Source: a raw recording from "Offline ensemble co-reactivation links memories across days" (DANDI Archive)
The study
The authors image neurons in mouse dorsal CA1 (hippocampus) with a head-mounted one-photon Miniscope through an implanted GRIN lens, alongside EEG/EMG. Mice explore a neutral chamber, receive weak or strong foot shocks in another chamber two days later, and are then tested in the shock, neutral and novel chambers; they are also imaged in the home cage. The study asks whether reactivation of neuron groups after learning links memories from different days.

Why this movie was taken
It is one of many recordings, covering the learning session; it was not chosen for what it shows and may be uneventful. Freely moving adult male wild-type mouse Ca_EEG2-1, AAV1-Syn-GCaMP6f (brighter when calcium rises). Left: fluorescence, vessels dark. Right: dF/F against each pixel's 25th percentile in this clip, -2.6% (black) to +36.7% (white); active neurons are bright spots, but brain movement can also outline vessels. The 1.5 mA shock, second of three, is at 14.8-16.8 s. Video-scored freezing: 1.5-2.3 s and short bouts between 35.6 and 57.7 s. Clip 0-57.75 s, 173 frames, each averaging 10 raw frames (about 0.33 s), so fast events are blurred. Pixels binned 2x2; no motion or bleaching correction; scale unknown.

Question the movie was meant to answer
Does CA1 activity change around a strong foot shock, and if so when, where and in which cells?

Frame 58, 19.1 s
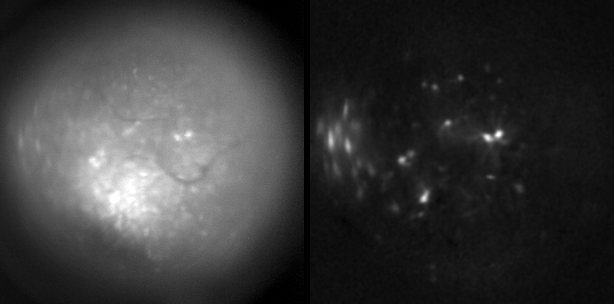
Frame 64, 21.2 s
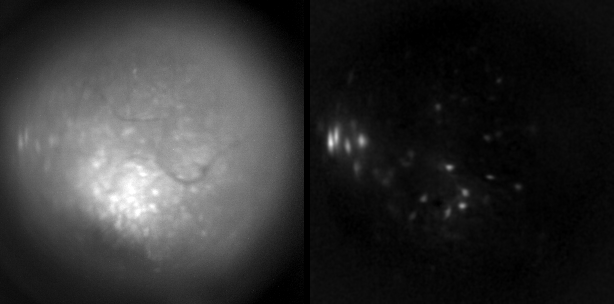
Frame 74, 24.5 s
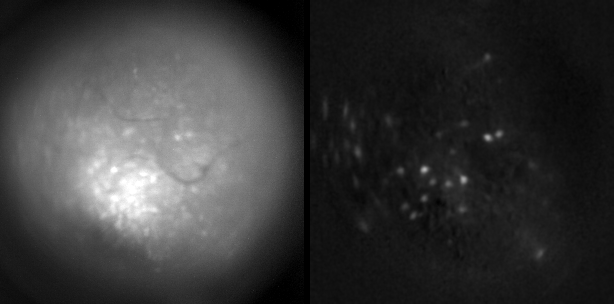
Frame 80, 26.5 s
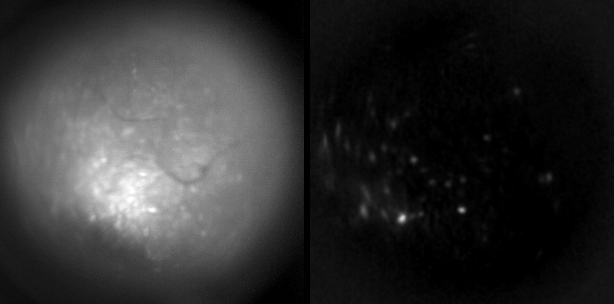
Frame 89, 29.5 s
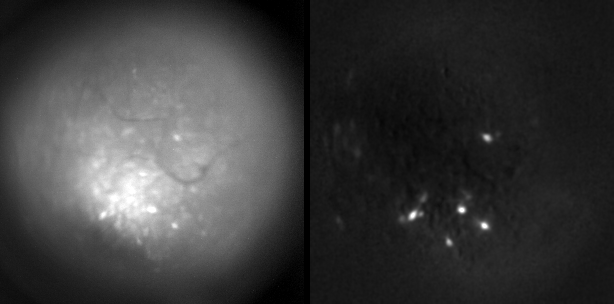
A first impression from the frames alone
One neuron of the pair above the curved vessel is first strongly active just after the shock, then fires repeatedly for the rest of the clip. Seen: this soma is near baseline in nearly all sampled pre-shock frames, apart from one faint nearby spot at 9.7 s that may be another cell. It flares with its partner at 19.1-19.5 s. It is then bright without an equally bright partner at 22.8, 29.5, 41.0, 47.0, 52.0 and 52.7 s, and bright with it at 24.5 s. The notes treat this as loose pair coupling. The before/after asymmetry is a separate point: a cell may have joined the active pool at the shock and stayed. Inference: shock-linked rise in excitability, a new place or arousal state, or chance turnover.

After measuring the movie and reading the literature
One cell's post-shock start fits ordinary turnover
One neuron in a mouse's hippocampus was silent for about 19 seconds and then fired seven to nine times after a foot shock, but 1 such cell in 138 is about what chance gives, and a cell at the same spot was already active two days earlier, so the shock cannot be credited.

Tests that would settle the cause could not be run: the other two shocks of the session, the mouse's position and a shock clip from another mouse are not available. The one test that could be run, comparison with chance, came out against the claim for the cell.

What is seen. After motion correction (shifts under 0.61 px) and separation of three overlapping cells, the cell nearer the densely labelled region has no detected event before 18.8 s and then nine onsets, two at the detection limit. The faint 9.7 s spot belongs to another cell 3.7 px away. The rise comes 2.0 s after the shock ended. The partner is also silent before the shock, responds weakly during it, and flares without the target at 27.2 s, between the stills the reader saw.

What is not supported is that the shock did this. One of 138 cells is silent that long and then has at least five events; shuffling gives 0.75 on average. Nine of 461 cells in three clips without shocks do the same. A cell at the same place was active in the neutral chamber two days earlier, so it did not first become active at the shock. It was not clearly seen in the home cage or at recall, which gives no support for later preferential reactivation.

Evidence against my reading deserves equal weight. Only 8 of 104 active cells are active both before and after the shock, a smaller share than in any of the three no-shock clips. In the shock clip 22 of 138 cells have their first event at 16.8-21.2 s against 12.1 expected (p=0.003); corrected for searching the whole clip this becomes p=0.18, and larger peaks occur in clips without shocks. The target is also unusually strong: matched on amplitude, chance gives such a cell in 11% of shuffles. The shuffle understates slow changes, as the home-cage clip shows (8 against 3.5). Total event rate does not rise after the shock.

Averaging ten raw frames blurs onset by about 0.33 s but cannot create 18 s of silence. The excerpt matters more: it begins after the first shock, so earlier firing in the session is unseen. The dF/F baseline comes from this clip, but the raw-panel signal shows the same events.

The nearest opened paper, PMC10368421, already reports shock-responsive and remapping CA1 cells in rats. What is left is one cell's timing, not beyond chance. I favour ordinary turnover (about 65%), with shock-linked recruitment at about 20%.

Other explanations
1. Shock-linked recruitment with lasting excitability: about 20%. For: first event 2.0 s after shock end and activity for 38 s; 22 of 138 cells have their first in-clip event at 16.8-21.2 s against 12.1 expected (p=0.003), with no excess in that window in three no-shock clips (p=0.19-0.88); 16.8-18.8 s p=0.011 and 18.5-20.1 s p=0.005 agree; low carry-over, 8 of 104. Against: 14.8-16.8 s p=0.80, 18.8-20.1 s p=0.14, 18.8-25.2 s p=0.09; windows were chosen after the fact, and over all 14-frame windows 16.8 s has family-wise p=0.18. The best window, 14.1-18.5 s (25 against 13.0), has family-wise p=0.036, but starts before the shock, and no-shock clips have larger peaks elsewhere. Event rate does not rise: 6.0/s before, 2.5 during, 5.7 at 16.8-21.2 s, 5.0 at 16.8-30.9 s. It is the second shock, so 'first' means first in this clip.

2. Arousal or movement alone: about 13%. Recorded movement peaks in the bin at about 15.4-17.3 s. No test against speed was run; firing continues during quieter periods.

3. Motion, saturation or neighbour bleed: about 2%. Fixed compact centroid, sharp rise and decay, sub-pixel shifts.

4. Sustained baseline rise instead of events: rejected; the trace returns to baseline between most events.

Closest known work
Nearest, opened in passages: PMC10368421, one-photon calcium imaging of rat CA1; about 35% of place cells shock-responsive, and place cells remap after avoidance learning. Same: single CA1 cells around shock. Differs: rats, position controlled, compared across days. Left as new: only one cell's timing in one clip, which is not beyond chance.

PMC10875141 (opened, passages): mouse CA1 bulk calcium is raised for about 20 s after foot shock. Differs: photometry; here event counts do not rise.

PMC7359370 (opened, passages): shock-responsive ventral CA1 cells and correlated ensembles at recall. Differs: ventral; our cell is silent during the shock.

PMC6608968 (opened, passages): CA1 'trace cells' become more active over trace-fear trials. Differs: tone and trace task.

PMC10039748, PMC12483510 (not opened; abstracts): partial remapping in aversive learning; new place fields even in familiar surroundings. Leads only.

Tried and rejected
Registration call failed on the installed library; replaced by direct cross-correlation. First detection (185 sources) included dim edge sources with shared event times, so counts were repeated with dim sources removed and a higher threshold (138 cells). The 9.4 s spot as an early target event: rejected by centroid. Home-cage demixed traces at the site are contaminated by a bright neighbour (negative weights); small events there were not counted. My earlier draft misstated the event rate around the shock and said that all narrower windows lose the first-event excess; both are corrected from checks.

